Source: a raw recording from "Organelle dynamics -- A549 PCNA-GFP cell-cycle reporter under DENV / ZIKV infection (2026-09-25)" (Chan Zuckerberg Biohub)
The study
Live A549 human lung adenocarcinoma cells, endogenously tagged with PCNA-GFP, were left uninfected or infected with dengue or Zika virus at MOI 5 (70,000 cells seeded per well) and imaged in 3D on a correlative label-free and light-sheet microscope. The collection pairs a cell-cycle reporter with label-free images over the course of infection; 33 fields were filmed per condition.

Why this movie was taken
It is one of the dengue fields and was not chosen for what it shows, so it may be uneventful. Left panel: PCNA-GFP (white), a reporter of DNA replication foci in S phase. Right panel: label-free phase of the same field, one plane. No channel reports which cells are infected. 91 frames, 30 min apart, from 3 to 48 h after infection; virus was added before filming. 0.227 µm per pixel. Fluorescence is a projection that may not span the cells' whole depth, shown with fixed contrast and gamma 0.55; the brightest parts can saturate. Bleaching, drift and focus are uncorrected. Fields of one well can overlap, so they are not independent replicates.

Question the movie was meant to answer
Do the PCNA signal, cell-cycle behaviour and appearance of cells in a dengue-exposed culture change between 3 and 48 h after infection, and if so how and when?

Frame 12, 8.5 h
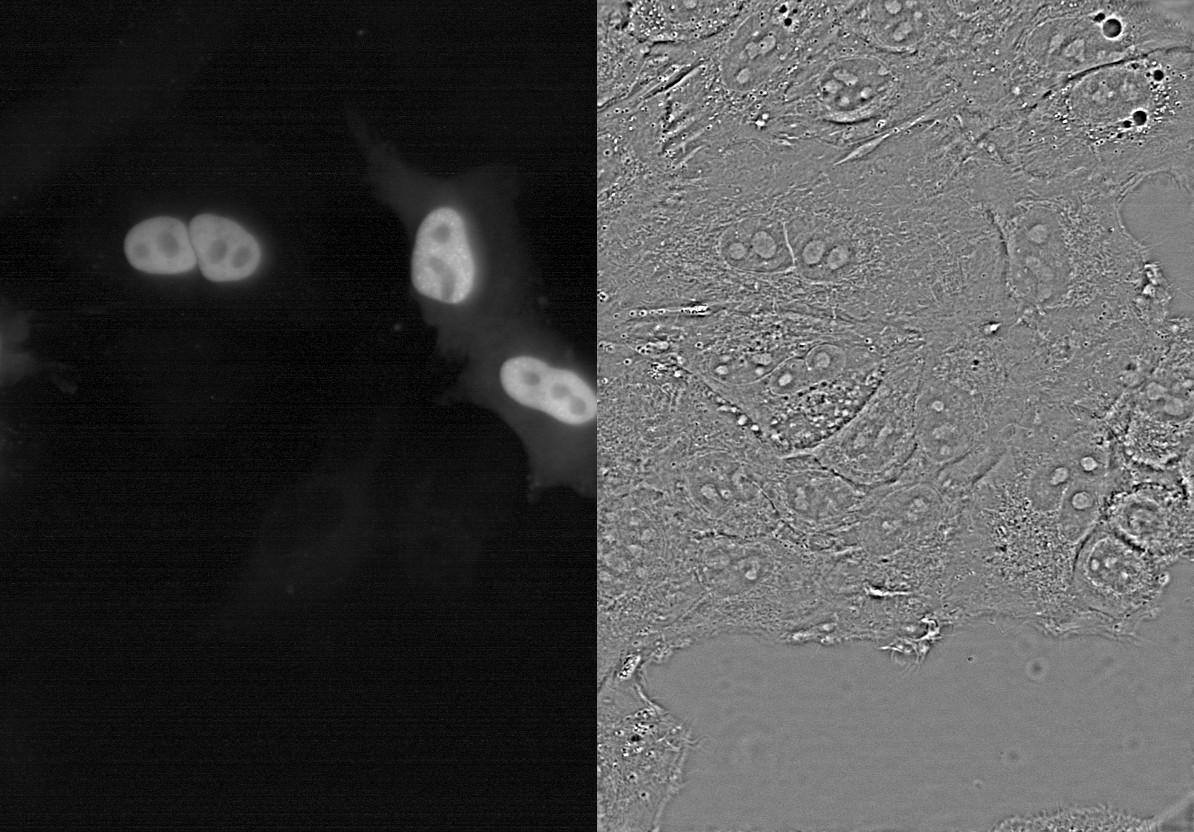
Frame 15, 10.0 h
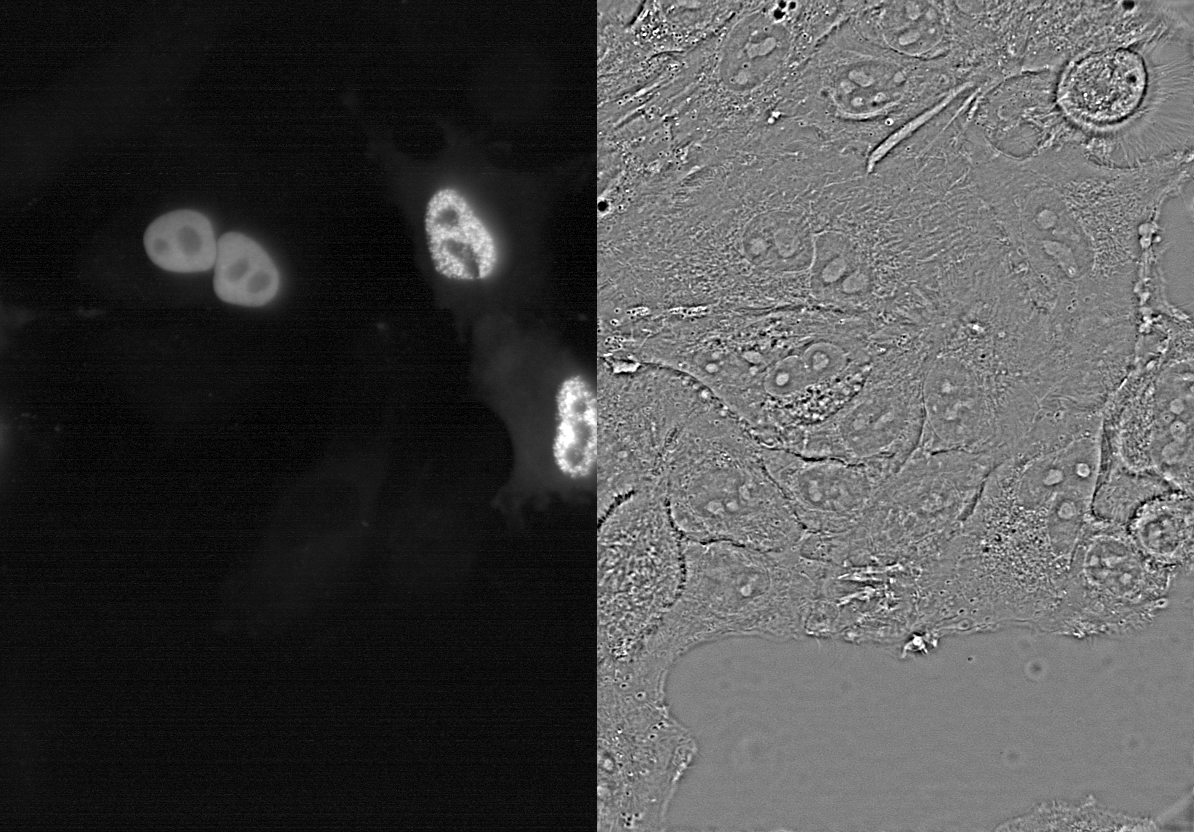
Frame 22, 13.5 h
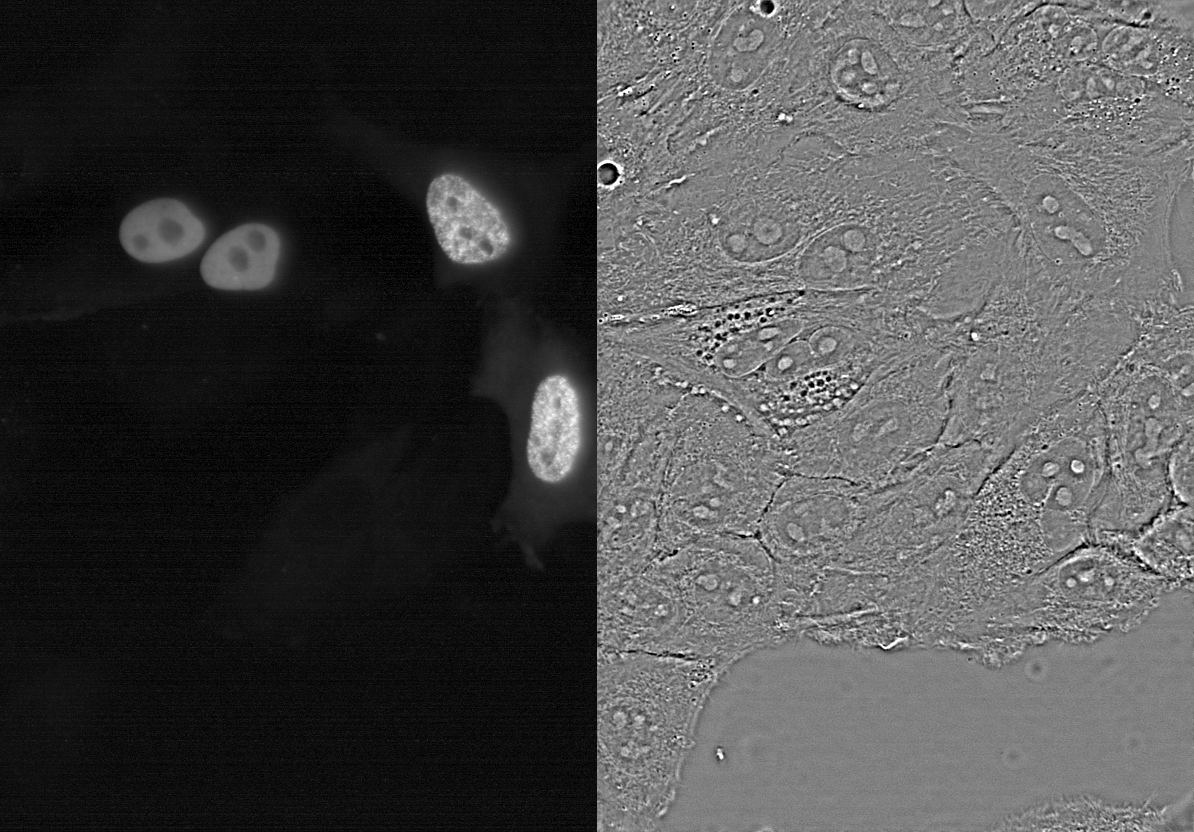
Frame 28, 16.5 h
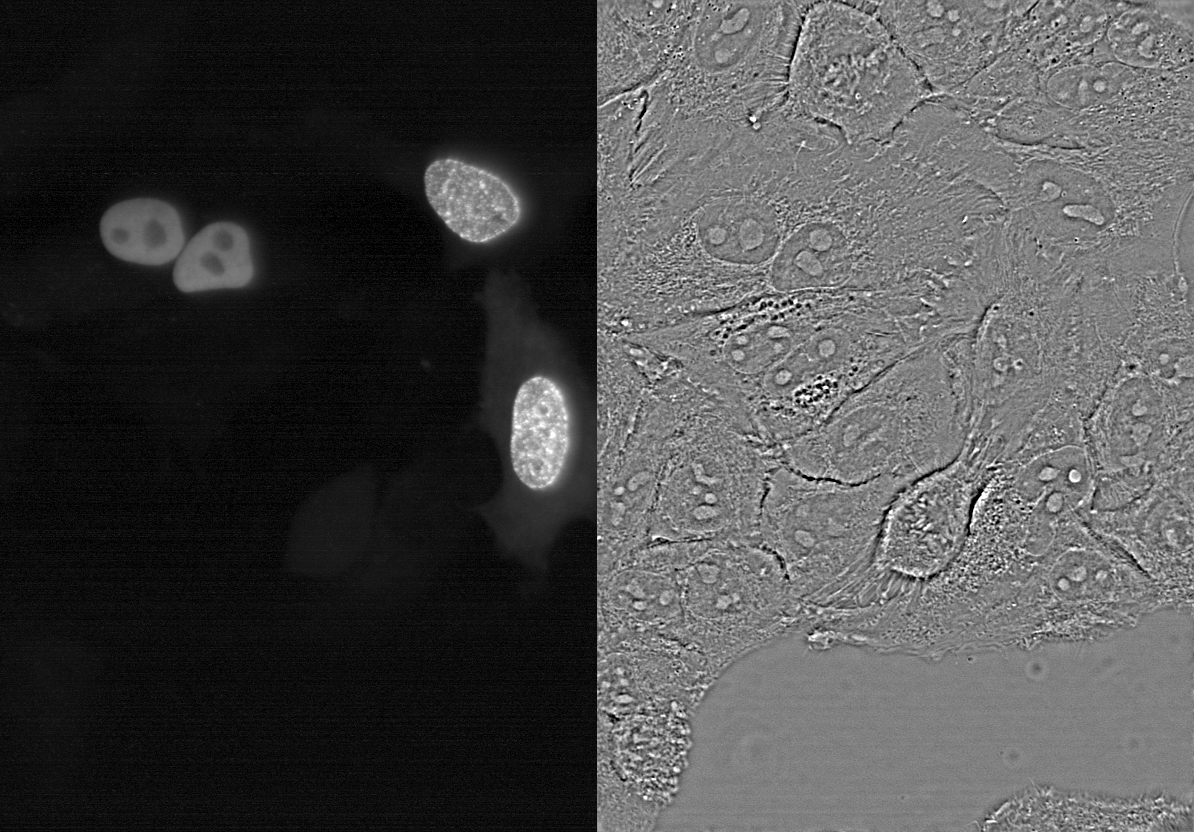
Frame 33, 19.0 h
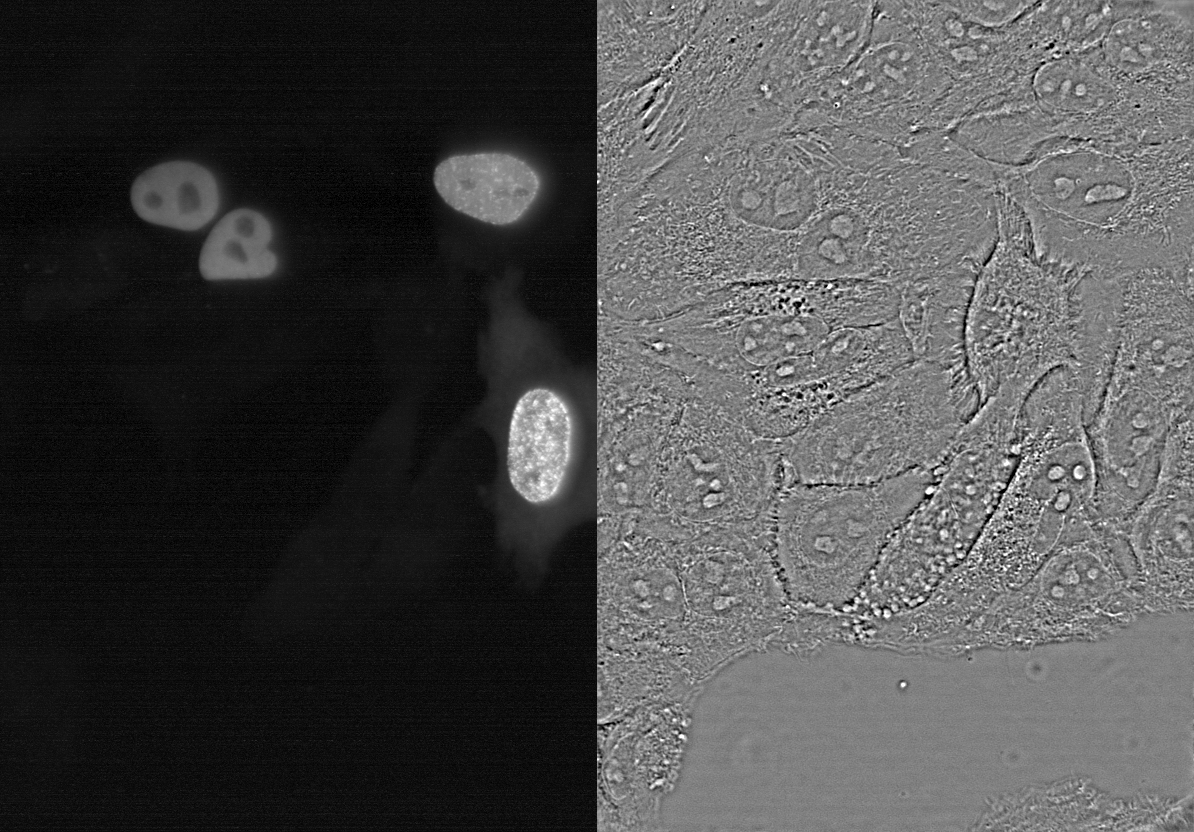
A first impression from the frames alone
S-phase foci disappear from a mid-S pattern, without the coarse late-S stage, and neither cell is seen to divide. Both nuclei load fine foci at 8.5-9 h and reach a mesh with rim and perinucleolar foci. The foci then dim in place, at about 19 h in the upper nucleus and 25-26.5 h in its neighbour. Few, bright, coarse late-S sites are not evident before PCNA turns uniform. The upper nucleus stays smooth for about 29 h to the end of the movie, and the other cell dies about 8 h after its foci fade. Earlier notes record that followed uninfected nuclei did pass through the coarse stage and divided within about 1.5-7 h of losing foci. Clamp unloading with late heterochromatin uncopied, followed by a block before mitosis, would fit. A checkpoint response or virus-driven loss of replication factors is a guess.

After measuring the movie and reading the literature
Dengue-exposed cells leave DNA copying without usual ending
In one dengue-exposed well, six of six measured nuclei that left DNA copying after 18 hours showed a weakened or missing final stage, and none was seen to divide, unlike uninfected cells and the three dengue-exposed cells that finished earlier; whether DNA was left uncopied was not tested.

What could not be tested comes first: no DNA content, EdU, infection marker, full z-stack or replicate well is available, so neither uncopied DNA nor a viral cause is shown.

PCNA is the clamp that holds DNA polymerase on DNA. As S phase proceeds its foci change from fine, to a mesh with rim, to a few bright clumps; PCNA then becomes uniform and the cell divides. The first reader noted two dengue-exposed nuclei that miss the clumped stage.

That is what the pixels show. Both nuclei load foci at 8.5-9 h. The upper one loses them between 18.5 and 19.5 h and stays smooth and undivided to 48 h. Its neighbour fades between 24 and 26.5 h and dies from 34.5 h. The neighbour saturates, so the upper cell is the firmer case.

Before exit, focal contrast reached 0.26-0.42 in eleven uninfected nuclei, 0.29-0.40 in three from the Zika well and 0.29-0.32 in three dengue nuclei finishing by 15.5 h. Dengue nuclei leaving from 18 h reached 0.15-0.24, six of six below all seventeen others, though narrowly. Nine of thirteen uninfected nuclei, three of four Zika-well nuclei and all three early dengue nuclei were seen to divide; none of nine late dengue nuclei was, but at least four of those died.

Several results cut against a strict reading. A second measure, spot brightness over background, overlaps controls. Two of the six late nuclei keep sparse late-like foci, so "blunted or absent" is the accurate wording. Some of these S phases are short (about 4.5-10 h), others long (about 17-19.5 h). One further dengue nucleus died still in S. An uninfected smooth nucleus and a Zika-well nucleus also died undivided.

Could the projection have made this? It may hide foci outside its depth, and saturation lowers contrast. It is unlikely to be the whole cause: the same processing shows coarse foci in every other exit, and a neighbour stayed sharp while one nucleus went smooth. Brightness dips at f41-43 in all movies, so flickers near 24 h are discounted.

The favoured inference is that infection starves or restrains late replication. Dengue represses host translation from 18 h in Huh7, and also in A549. The nearest known result is that low-dose hydroxyurea abolishes mid and late PCNA patterns; there the cells still finished S, so a missing pattern does not prove uncopied DNA. Weaker clusters followed by a G2 block, or general sickness, remain serious rivals.

The record reports nothing of this, and searches found no dengue match. What seems new is the timed loss in a dengue-exposed culture. EdU and DNA content in tracked, antigen-stained cells from replicate wells would decide.

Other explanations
1. Late DNA is copied but with fewer or weaker PCNA clusters, then a G2 block (about 35%). For: the hydroxyurea cells in PMC3447815 lost these patterns yet completed S; 2 of 6 late dengue nuclei show sparse late-like foci; nuclear areas are like controls (main upper 6,292 px v 3,195-7,347, some cut by the frame edge). Against: several exits came after only 4.5-10 h of foci.
2. General sickness or dying cells rather than a specific effect on replication (about 20%, may coexist). For: at least 4 of 9 died; an uninfected bright smooth nucleus also died undivided, and Zika Z1 died undivided. Against: main upper intact 29 h after losing foci.
3. Well effect unrelated to virus (about 10%): one well per condition. Against: 3 of 3 early exits in it are normal.
4. Projection, saturation or focus as the whole cause (about 8%). For: projection may miss depth; saturation flattens the lower nucleus; all movies dim at f41-43. Against: same processing shows coarse foci in 20 of 20 other exits by eye; the upper nucleus has few saturated pixels; neighbours stay sharp at f33-37.
5. Ordinary A549 variation (<5%): 0 of 13 uninfected exits skipped the stage.

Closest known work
Nearest opened: PMC3447815 (passages). Endogenous PCNA live imaging; low-dose hydroxyurea causes loss of mid- and late-S patterns though cells finish S. Same: missing late pattern. Differs: drug, no virus, S completed; it also warns that large globular foci vary with the reporter. Left as new: seeing a comparable loss, timed from about 18 h, in a dengue-exposed culture, without later division.
PMC11765805 (opened, passages): nucleotide depletion removes PCNA foci quickly and reversibly. Same: loss and return of foci. Differs: drug, acute.
PMC5225315 (opened, passages): dengue represses host translation from 18 h (Huh7), also in A549. Same: virus and timing. Differs: passages read do not cover the cell cycle.
PMC9093132 (opened, passages): Zika in neural progenitors, DNA damage without Chk1/Chk2 activation, unscheduled mitosis; differs in virus, cell and direction.
PMC10653888 (not opened, abstract): eIF2alpha phosphorylation peaks at 24 h in dengue and Zika infection; translation arrest only with DENV4.
PMC9937006 (not opened, abstract): a coronavirus polymerase and helicase bind DNA polymerase delta and arrest cells in S.
PMC8874441 and PMC13645362 (not opened, abstracts): other viruses altering the cell cycle.

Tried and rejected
Strict claim that late dengue nuclei never show coarse-like foci: rejected (0155_b and 0267_b do). Second contrast measure as confirmation: failed, ranges overlap. S-phase length as a uniform marker: rejected, four short (about 4.5-10 h) and two long (about 17 and 19.5 h). Dengue-versus-Zika specificity: not claimed, with one Zika field, exits only to about 27 h and infection unknown. Flicker at f43-44 as biology: not accepted, as brightness dips at f41-43 in all movies. Tracks of touching nuclei merged or swapped: U395_5, D267_d and D155_c are by eye only; D267_c's window maximum (0.21) is its early-S onset. Scoring was not blind. Searches found no dengue report of this, but cover only open titles and abstracts.

